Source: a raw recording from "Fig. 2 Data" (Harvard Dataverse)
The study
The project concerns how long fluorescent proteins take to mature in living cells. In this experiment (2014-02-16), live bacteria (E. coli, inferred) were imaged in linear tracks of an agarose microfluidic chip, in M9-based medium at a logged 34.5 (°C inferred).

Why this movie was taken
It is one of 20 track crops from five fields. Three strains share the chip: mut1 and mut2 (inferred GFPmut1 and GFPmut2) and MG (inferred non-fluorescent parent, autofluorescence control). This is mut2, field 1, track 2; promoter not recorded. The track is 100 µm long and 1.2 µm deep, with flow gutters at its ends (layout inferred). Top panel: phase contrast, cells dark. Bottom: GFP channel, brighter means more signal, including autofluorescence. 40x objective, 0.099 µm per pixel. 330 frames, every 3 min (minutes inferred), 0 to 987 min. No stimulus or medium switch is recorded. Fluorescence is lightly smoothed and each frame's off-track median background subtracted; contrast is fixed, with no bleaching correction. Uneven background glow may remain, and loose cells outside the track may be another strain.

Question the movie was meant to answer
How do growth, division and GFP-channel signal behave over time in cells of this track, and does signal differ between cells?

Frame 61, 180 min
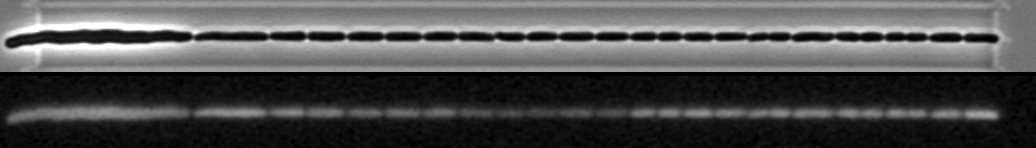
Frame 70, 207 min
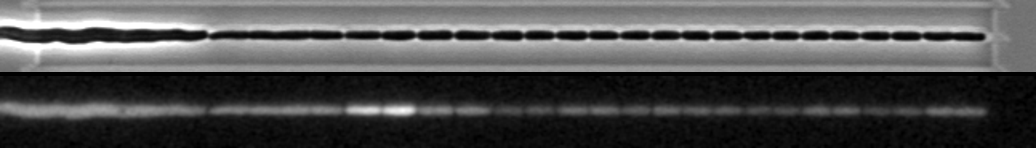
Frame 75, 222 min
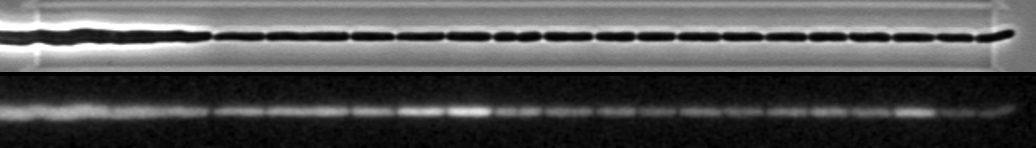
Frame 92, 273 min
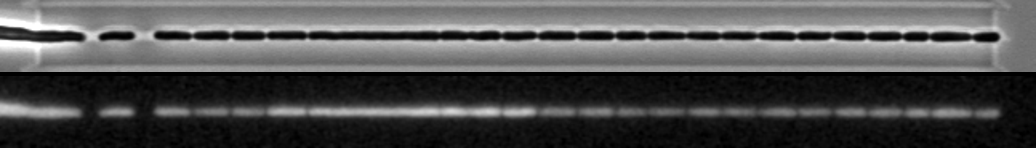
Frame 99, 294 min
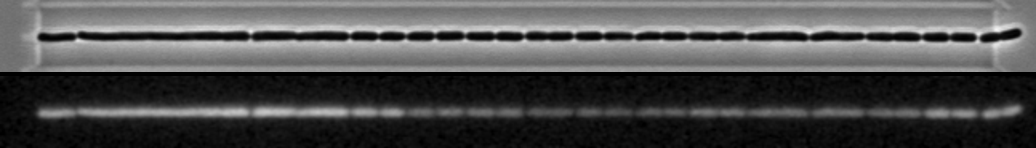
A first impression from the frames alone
A filament briefly opens a phase-bright, GFP-free pocket, concentrates its GFP, then reverses within one frame. In the notes (from frames not all on these sheets), a phase-bright, GFP-excluding pocket opened and closed between 243 and 264 min. At 255 it spanned the cell while that cell's GFP rose about 40%, and both reversed by 258. Neighbours did not change, so a medium or lamp change is unlikely. From established knowledge, plasmolysis pulls cytoplasm off the wall and concentrates it, but usually after an external osmotic upshift, and none is recorded. A single cell shrinking and refilling without losing GFP would suggest a local solute leak or a failed, resealing septum (inference).

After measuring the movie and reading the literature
One swollen bacterium's cytoplasm briefly retracts, then recovers
In one abnormally thick, long bacterium, and not in its neighbours, the cell contents pulled away from the wall across the whole cell width in a single image, the green signal rose by about 40%, and both had mostly reversed three minutes later, though no change of medium was recorded and the cause is unknown.

First, what could not be tested. Whether the pocket is periplasm, whether solute leaked and whether a breach resealed need membrane labels, a permeability dye and faster imaging. Conservation of GFP in the whole cell cannot be measured, because its left part lies outside the crop. In the visible part that test came out against the first reader.

What is seen is one event in one cell. From about 75 min a cell swells and becomes a long, thick filament. A small phase-bright, GFP-free notch appears on its lower wall at frame 82. At frame 86 (255 min) it spans the cell as a bubble about 1.8 µm long beneath a continuous outline, with smaller retractions elsewhere. Three minutes later only a weak notch remains. At frame 86 the green signal per length rises 43%, then falls 28%, against ordinary scatter of 7.7% in this filament; cells to its right change by about 1% or less. The pole retracts 4-6 pixels, the shaft thins by about 2-5%, and both reverse. Lamp, focus, saturation and repeated frames are excluded. Smoothing and 1.6x enlargement soften edges but cannot create a cell-wide pocket; cropping does hide half the mass balance, and 3-min sampling hides the true duration.

Against a simple concentration account: visible signal, pocket included, rises 17.5%, and the shaft rises about 50%. Removing water radially does not raise widefield light; visible gap and shortening cover about 15 of 40 points. Outside frame 86, pocket size does not predict brightness (rho 0.06, p 0.82); frame 84 has a larger pocket than frame 89 without a rise. The pocket was also not closed by 264 min: it was enlarging when lost. The extra light may come from off-frame cytoplasm, altered emission or autofluorescence. The last cannot be dismissed: one misshapen cell in the GFP-free MG track transiently reached about 209 counts per column against a track median near 52.

None of 5 other movies had a comparable in-track filament, so repetition is untestable.

The best explanation is transient plasmolysis-like turgor loss in an abnormal filament. A resealing leak is possible but unproven, and a disturbance at the unseen gutter mouth remains open.

The source paper could not be opened; the record does not mention the event. The nearest paper opened, PMC8386018, shows plasmolysis in elongated envelope mutants by electron microscopy; recovery after imposed shock is known (PMC3325977; PMC8372035). What is left is one filmed, unforced retraction and recovery: a new case of a known kind, n = 1.

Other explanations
(1) Lamp, exposure or focus artefact: about 2%; neighbours flat, phase shows the pocket, sharpness stable. (2) Gap between two already separate cells: about 4%; continuous outline, notch before and after. (3) Partial or failed septum as the anchoring site, compatible with plasmolysis: about 25%; the pocket keeps one wall site as the filament slides (x 77->55), but no constriction is seen. (4) Bubble or vesicle pressing on the cell: about 5%; does not explain pole retraction and shaft-wide brightening. (5) Local osmotic or mechanical disturbance at the gutter mouth where the filament projects: about 18%; unseen. (6) Autofluorescence (oxidised flavin) or GFP pH change contributes to the brightening: about 40%. The main movie's rise is about 390 counts per column. Normal MG cells give about 80, but one misshapen cell in the GFP-free MG track rose from about 110-120 to about 209 counts at ordinary width (track median 52-73) and fell again within about 15 min. A filament of larger cross-section would still need a larger rise in one 3-min step, so this is possible, not shown. (7) Axial inflow of cytoplasm from the off-frame part contributes: about 45%, not testable in this crop.

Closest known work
Nearest opened: PMC8386018 (passages): elongated E. coli ΔmlaEΔnlpI mutants show large periplasmic spaces and plasmolysis in about 50% or more of cells with no osmotic shift mentioned in the passages read; same: plasmolysis in elongated, envelope-defective cells; differs: electron microscopy, no time course or reversal in what I read. What is left as new: one filmed retraction and recovery within 3 min. PMC3325977 (passages): cytoplasmic and total volume of single E. coli cells during imposed hyperosmotic shock, with recovery; differs: external shock. PMC8372035 (passages): sorbitol shock shortens untreated E. coli by ~7% with recovery, and β-lactam bulging leads to lysis; differs: imposed shock or drug. PMC9111525 and PMC2749335 (passages): no comparable event in the passages read. Abstracts only: PMC4570785 (defensin-induced plasmolysis), PMC8418109 and PMC6482933 (imposed upshift).

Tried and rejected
Lamp, exposure or focus change (neighbours, background, sharpness flat). Saturation (none). Repeated or spliced frames (each successive pair around frame 86 differs, mean 6-10 grey levels in the rest of the track). Cell-cell gap (outline continuous). Conserved signal with reduced area (failed in view). Pocket size predicting brightness (failed: rho 0.06 without frame 86), so my earlier suggestion of a repeated coupling at frame 89 is withdrawn. Brightness against pole retraction (rho -0.29, p 0.16). Automatic pocket detector across tracks: caught frame 86, but elsewhere hit channel mouths and, in FOV004-003, ordinary positions in nearly every frame, so not used. A track-average spike check is also unusable as a base rate: FOV005-003 is partly empty. Checks failed and were rerun. All 10 searches used.

